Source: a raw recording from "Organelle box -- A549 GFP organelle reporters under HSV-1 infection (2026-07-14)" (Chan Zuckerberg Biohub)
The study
Live human A549 lung adenocarcinoma cells, each well carrying one GFP-tagged organelle marker, are left uninfected or infected with mCherry-tagged herpes simplex virus 1 (HSV-1) at MOI 3, and imaged by spinning-disk confocal every 3 h.

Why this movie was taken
It is one field of an uninfected control well (A5), one of 18 control fields for this marker, for comparison with 32 infected fields. It was not chosen for what it shows. Top left: GFP-tagged PNPLA2, a marker for lipid droplets, as a maximum projection that may not span the cells' whole depth. Top right: label-free phase reconstructed from brightfield, one plane. Bottom left: the virus's mCherry channel, one plane; no virus was added here. Bottom right: Hoechst (DNA), one plane. There are 7 frames, at 0, 3, 6, 9, 12, 15 and 18 h, timed from virus addition to the infected wells; 0.351 µm per pixel. Fluorescence is shown with gamma 0.7 and fixed contrast, and the brightest parts can saturate. Bleaching, drift and focus are uncorrected. Cells can move, divide or detach unseen between frames.

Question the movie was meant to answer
Without infection, what do the PNPLA2 signal, cell shape, cell number and nuclei do over 18 h, if anything?

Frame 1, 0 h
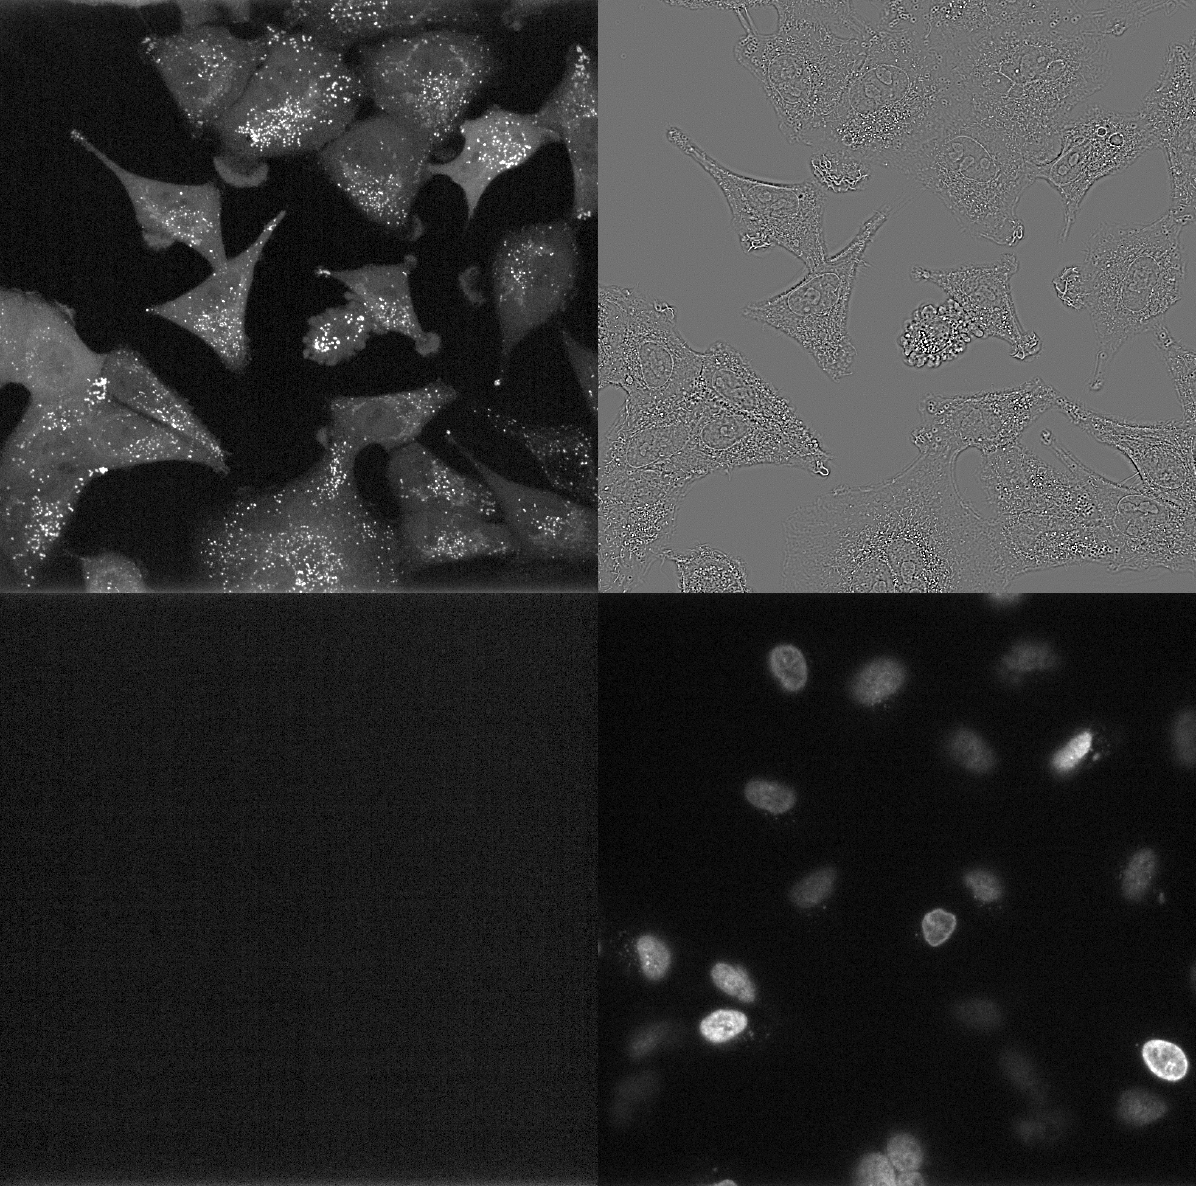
These are A549 lung adenocarcinoma cells carrying GFP-tagged PNPLA2 (ATGL), the lipase that takes the first fatty acid off stored triglyceride. In other work, PNPLA2 reaches lipid droplets from the ER and cytosol, and co-factors such as CGI-58 and G0S2 set its activity. Its fatty acids feed mitochondria, membranes and signalling. The signal therefore reports where the enzyme sits, not how fast it works. HSV-1 could alter this lipid economy and cell shape, so this uninfected well gives the baseline.

The cells hold PNPLA2 in two pools: bright puncta, probably droplets, and a dimmer haze through the cytoplasm. Many cells gather their puncta to one side of the nucleus, while the large cell at the lower edge scatters them widely. Droplet load and haze differ between neighbours, as expected if lipid stores and expression vary from cell to cell.

The culture is subconfluent, with spread cells, long tapered tails suggesting migration, and open space for movement or division. Nuclei look mostly oval and interphase, with no clear mitotic figure; focus contributes to their uneven Hoechst brightness. One contracted, heavily blebbed cell in the middle, with a small, rim-stained nucleus and large bright puncta, is probably stressed or dying. The mCherry channel is dark, as expected without virus.

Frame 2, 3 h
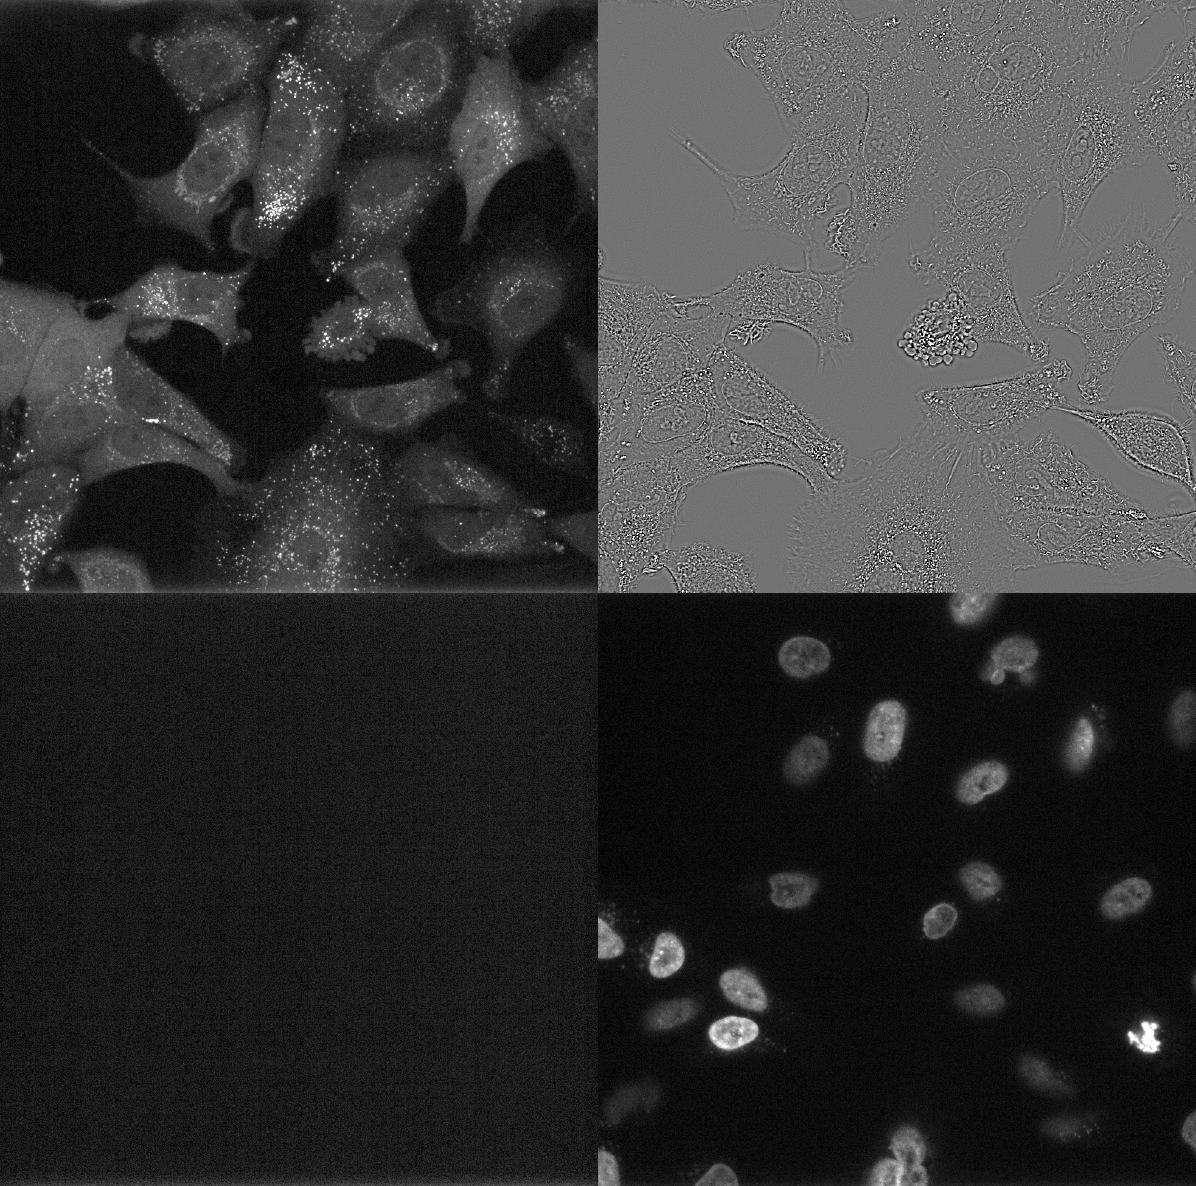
The cells remodel and crawl in this well without virus, and one has probably entered mitosis. At the right, a nucleus that was bright and still smoothly bounded at 0 h is now a compact, irregular, intensely Hoechst-bright clump in a spindle-shaped cell with sharp phase edges. This fits prometaphase chromosomes; three hours is long for prophase, so at 0 h the cell was more likely in late interphase. A collapsing, dying nucleus remains possible.

The two tapered cells have moved apart: the upper one's nucleus advanced away from its tail, which has thinned like a retraction fibre, while the lower one lost its upward tail and reached the cluster beside it.

PNPLA2 puncta have become smaller and dimmer rather than fewer: their summed signal falls by about 40% at a similar count, while the cytoplasmic haze falls by only about 13%. Nuclear rims and reticular, ER-like signal therefore stand out. Defocus would enlarge and merge puncta, so it fits poorly; shrinking droplets or PNPLA2 leaving them would fit, but with no lipid dye, lipolysis cannot be inferred.

The blebbed cell persists with its nucleus unfragmented, so it has not visibly progressed through apoptosis.

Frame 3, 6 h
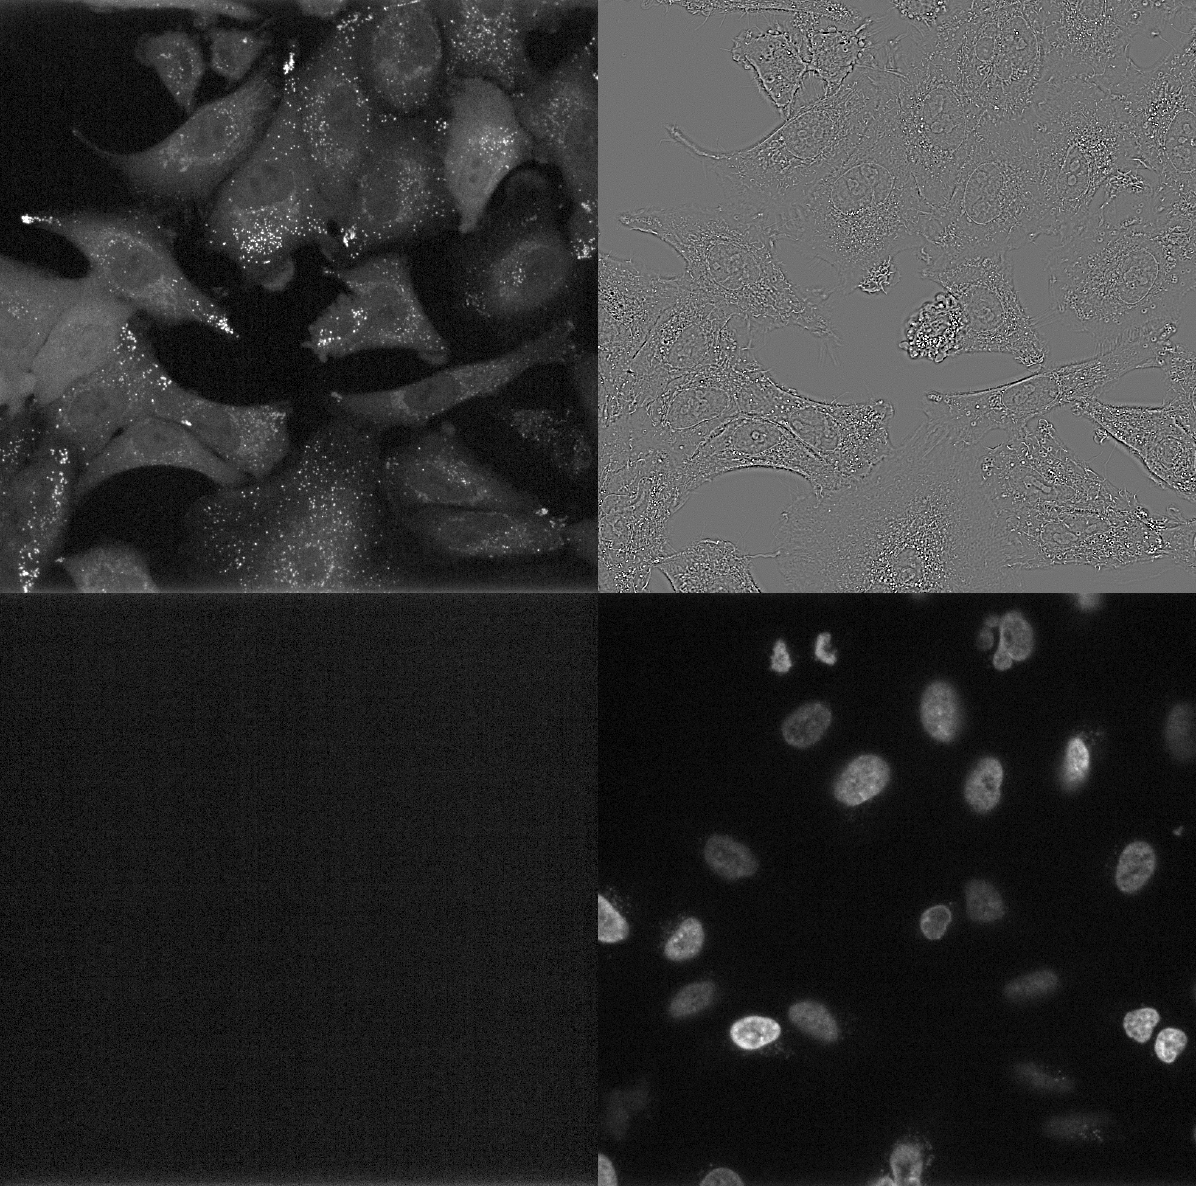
The culture is proliferating: the compact clump in the right-hand spindle cell has become two rounded nuclei side by side. This confirms mitosis and rules out the dying nucleus I left open. Chromosomes have separated and nuclei reformed, but I cannot see whether the cytoplasm has split.

A second cell, at the upper left, went from one oval interphase nucleus to two small daughters within 3 h. Their still compact, crescent-like chromatin fits late telophase or very early G1, so this pair probably divided later than the first. Each daughter holds PNPLA2 puncta, as expected if droplets are shared out between them.

The tapered cell below slid along the edge of the bright cluster it had reached, its nucleus moving roughly 25 µm while it stayed in contact, and stretched between two tips with bright PNPLA2 puncta, perhaps droplets carried into its extensions. Elsewhere puncta shift without a marked shared rise or fall.

The lobed nucleus near the top keeps its small satellite bodies, probably micronuclei from an earlier faulty division. The blebbed cell's nucleus is still intact.

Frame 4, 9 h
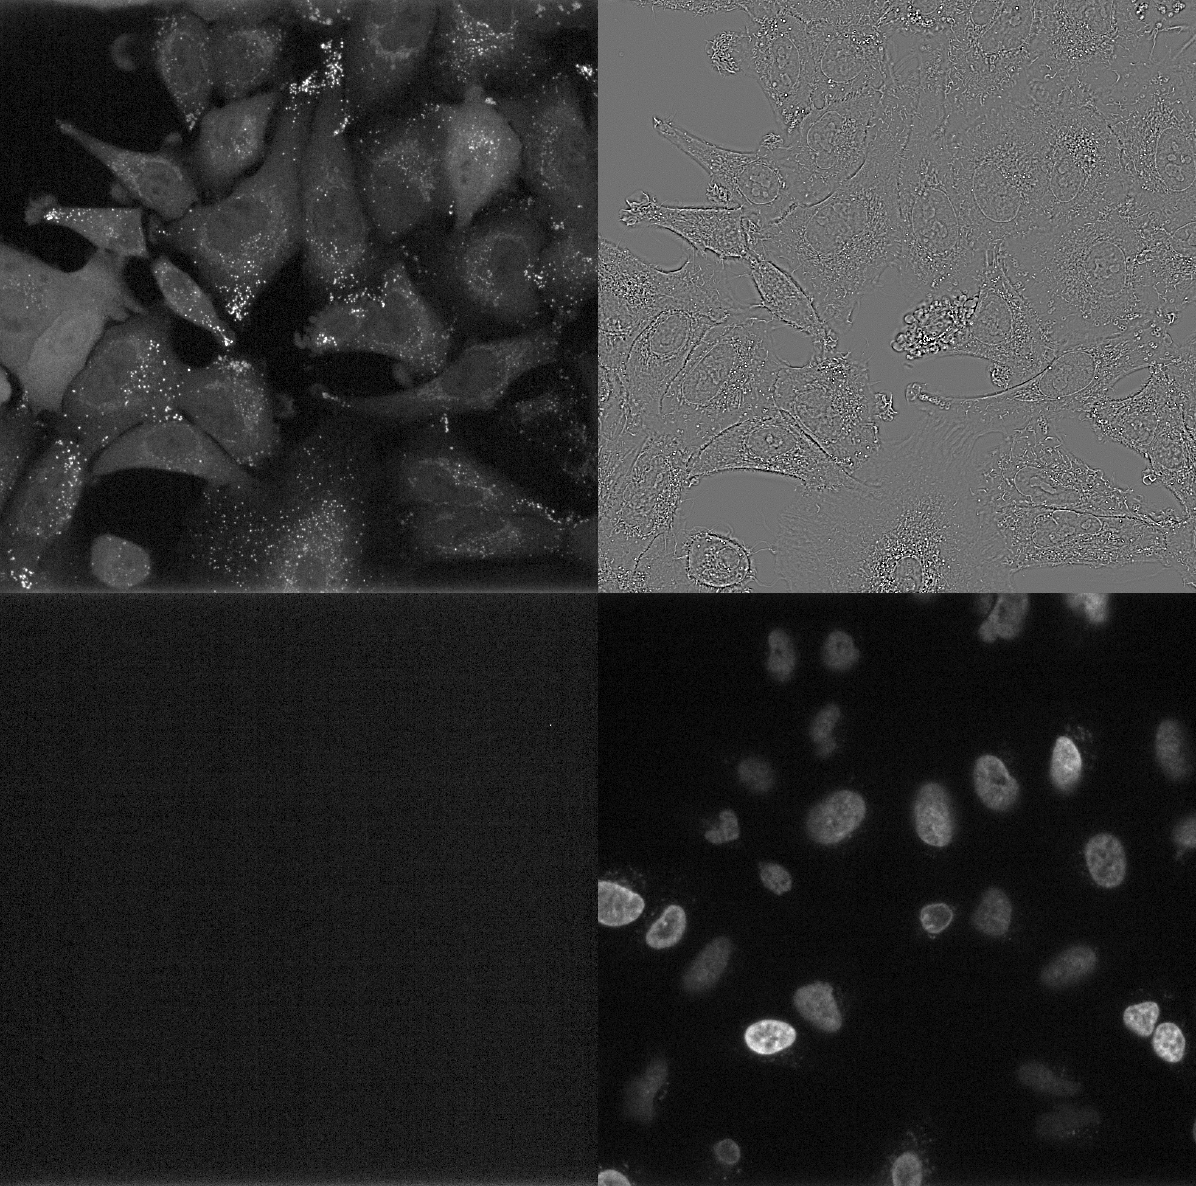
Proliferation continues, with two more cells having probably divided unseen between frames. The tailed cell at the upper left and the two-tipped cell below it have been replaced by four smaller cells, each with a small nucleus. One upper daughter appears to keep the old tail. Each lower daughter holds one punctum-rich tip, so the mother's axis probably set the division axis and shared the PNPLA2-marked droplets, although cells moving in remain a less likely source. Kidney-shaped or notched nuclei fit early G1.

The earlier upper-left daughters have larger, rounder, less condensed nuclei and have spread, supporting the telophase or early-G1 reading. The right-hand sister nuclei still sit together.

Near the lower left edge, a cell has rounded up, with mostly diffuse PNPLA2 and a small, ring-like Hoechst profile. It could be entering mitosis, but its dim DNA leaves shrinkage or stress possible.

The blebbed cell's protrusions extend further, yet its rim-stained nucleus persists. PNPLA2 puncta gather at several cell edges without a culture-wide rise or fall.

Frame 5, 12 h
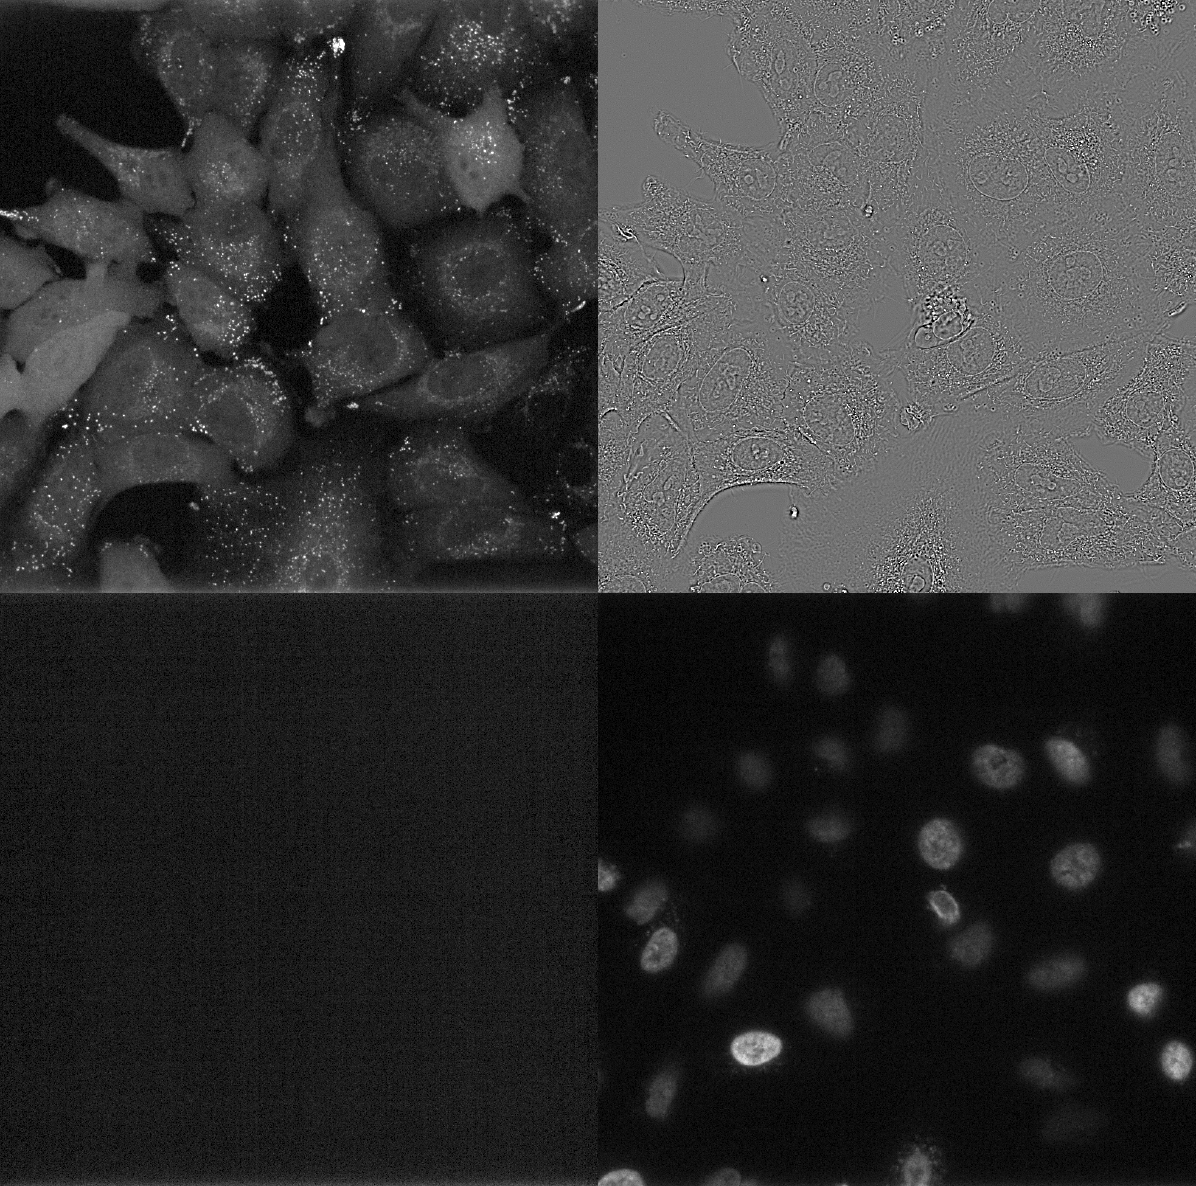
The culture keeps dividing and its recent daughters spread into a more continuous sheet. Two cells have probably divided unseen. The large cell at the upper centre-left, which had one big oval nucleus at 9 h, now has two smaller nuclei along its former long axis. At the left edge, the diffusely PNPLA2-bright cell with a big nucleus has given way to two cells with equal haze and smaller nuclei, separated by a fresh boundary. Neighbours moving in cannot be excluded.

The daughters of the two-tipped cell have broadened, and PNPLA2 puncta now scatter through their cytoplasm, although one daughter keeps a bright clump in its outer tip. This supports division and suggests that droplets redistribute as cells respread. The bright edge clusters at the top centre have partly dispersed, leaving one compact clump.

The right-hand sister nuclei have moved from about 13 to 25 µm apart in what look like separate cells, so cytokinesis is probably complete.

The rounded lower-left cell has flattened with one visible nucleus, arguing against death; a sister beyond the field remains possible. The blebbed cell has retracted its protrusions into a compact mass, its rim-stained nucleus narrower but unfragmented. Many dimmer nuclei probably reflect focus or fading.

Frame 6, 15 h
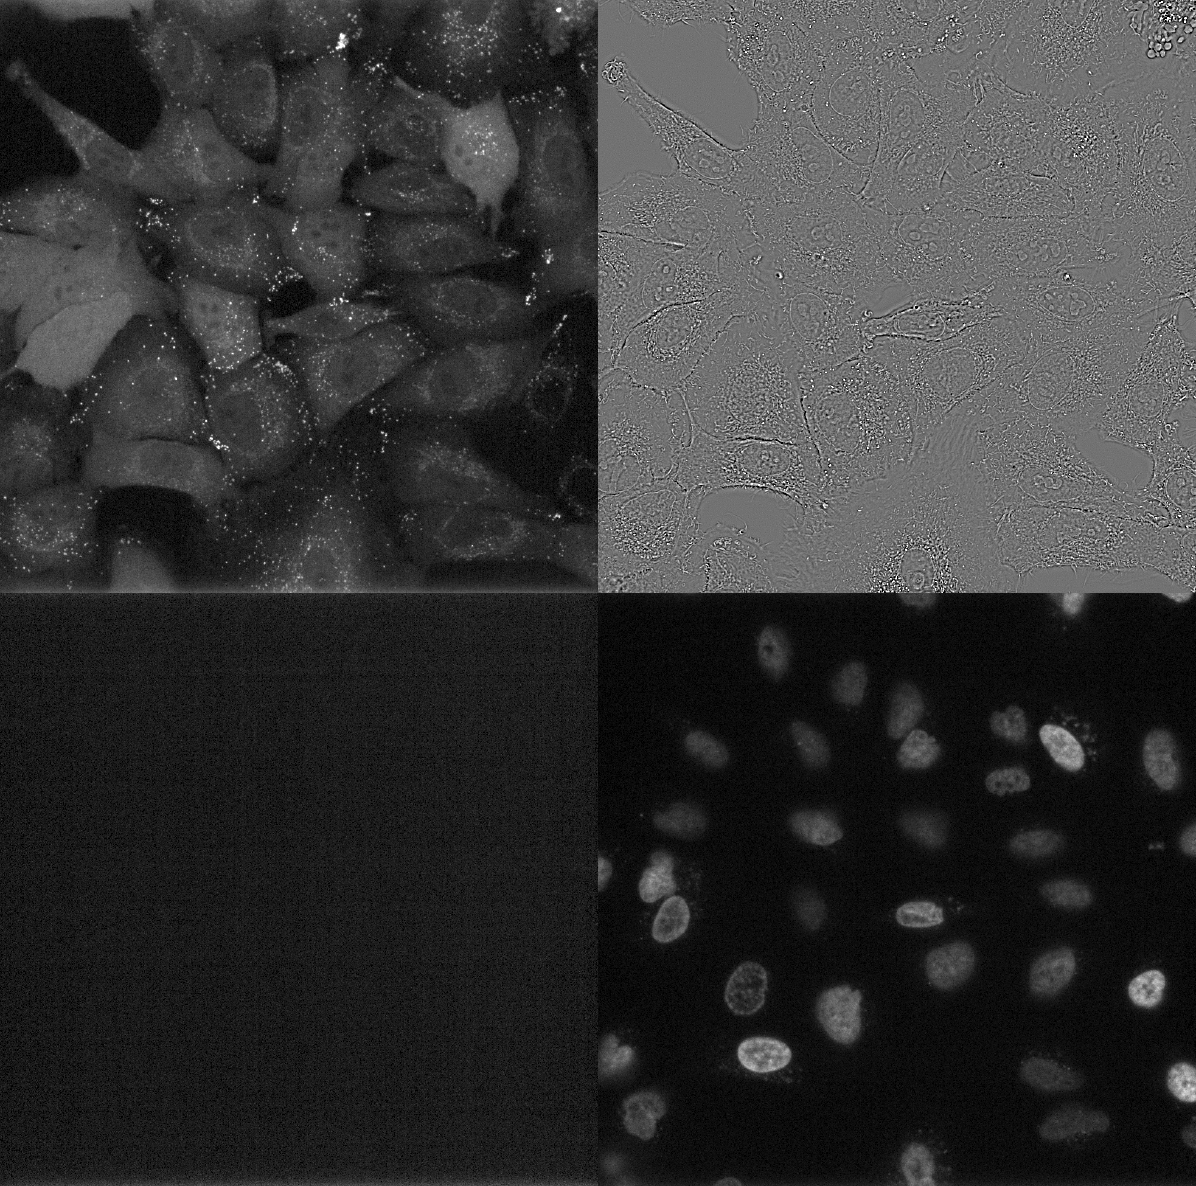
The culture keeps dividing, and three cells have probably completed mitosis unseen. In the upper right half, three large round nuclei have given way to three pairs of smaller nuclei, several of them notched as in early G1. The clearest mother was the broad cell right of centre, now replaced by two slender cells side by side, each with perinuclear PNPLA2 puncta. The central mother had a long upward process, and one daughter seems to lie along it, although cells moving in remain possible.

The blebbed cell appears to have relaxed: its blebs are gone, and a spindle-shaped cell lies there with a longer, still rim-stained nucleus. Reversible contraction fits better than steady progress to death, unless it detached and was replaced. A second blebbing cell, with large bright PNPLA2 puncta, now reaches in at the upper right corner, so the behaviour is not unique here.

At the upper left, the tailed cell pushed its process tip about 25 µm into open space and its nucleus followed, so that "tail" now acts as a leading process. Summed PNPLA2 puncta signal falls by about a quarter while the haze barely changes, unevenly between cells. Focus also shifts across this interval, so the drop need not all be droplet biology.

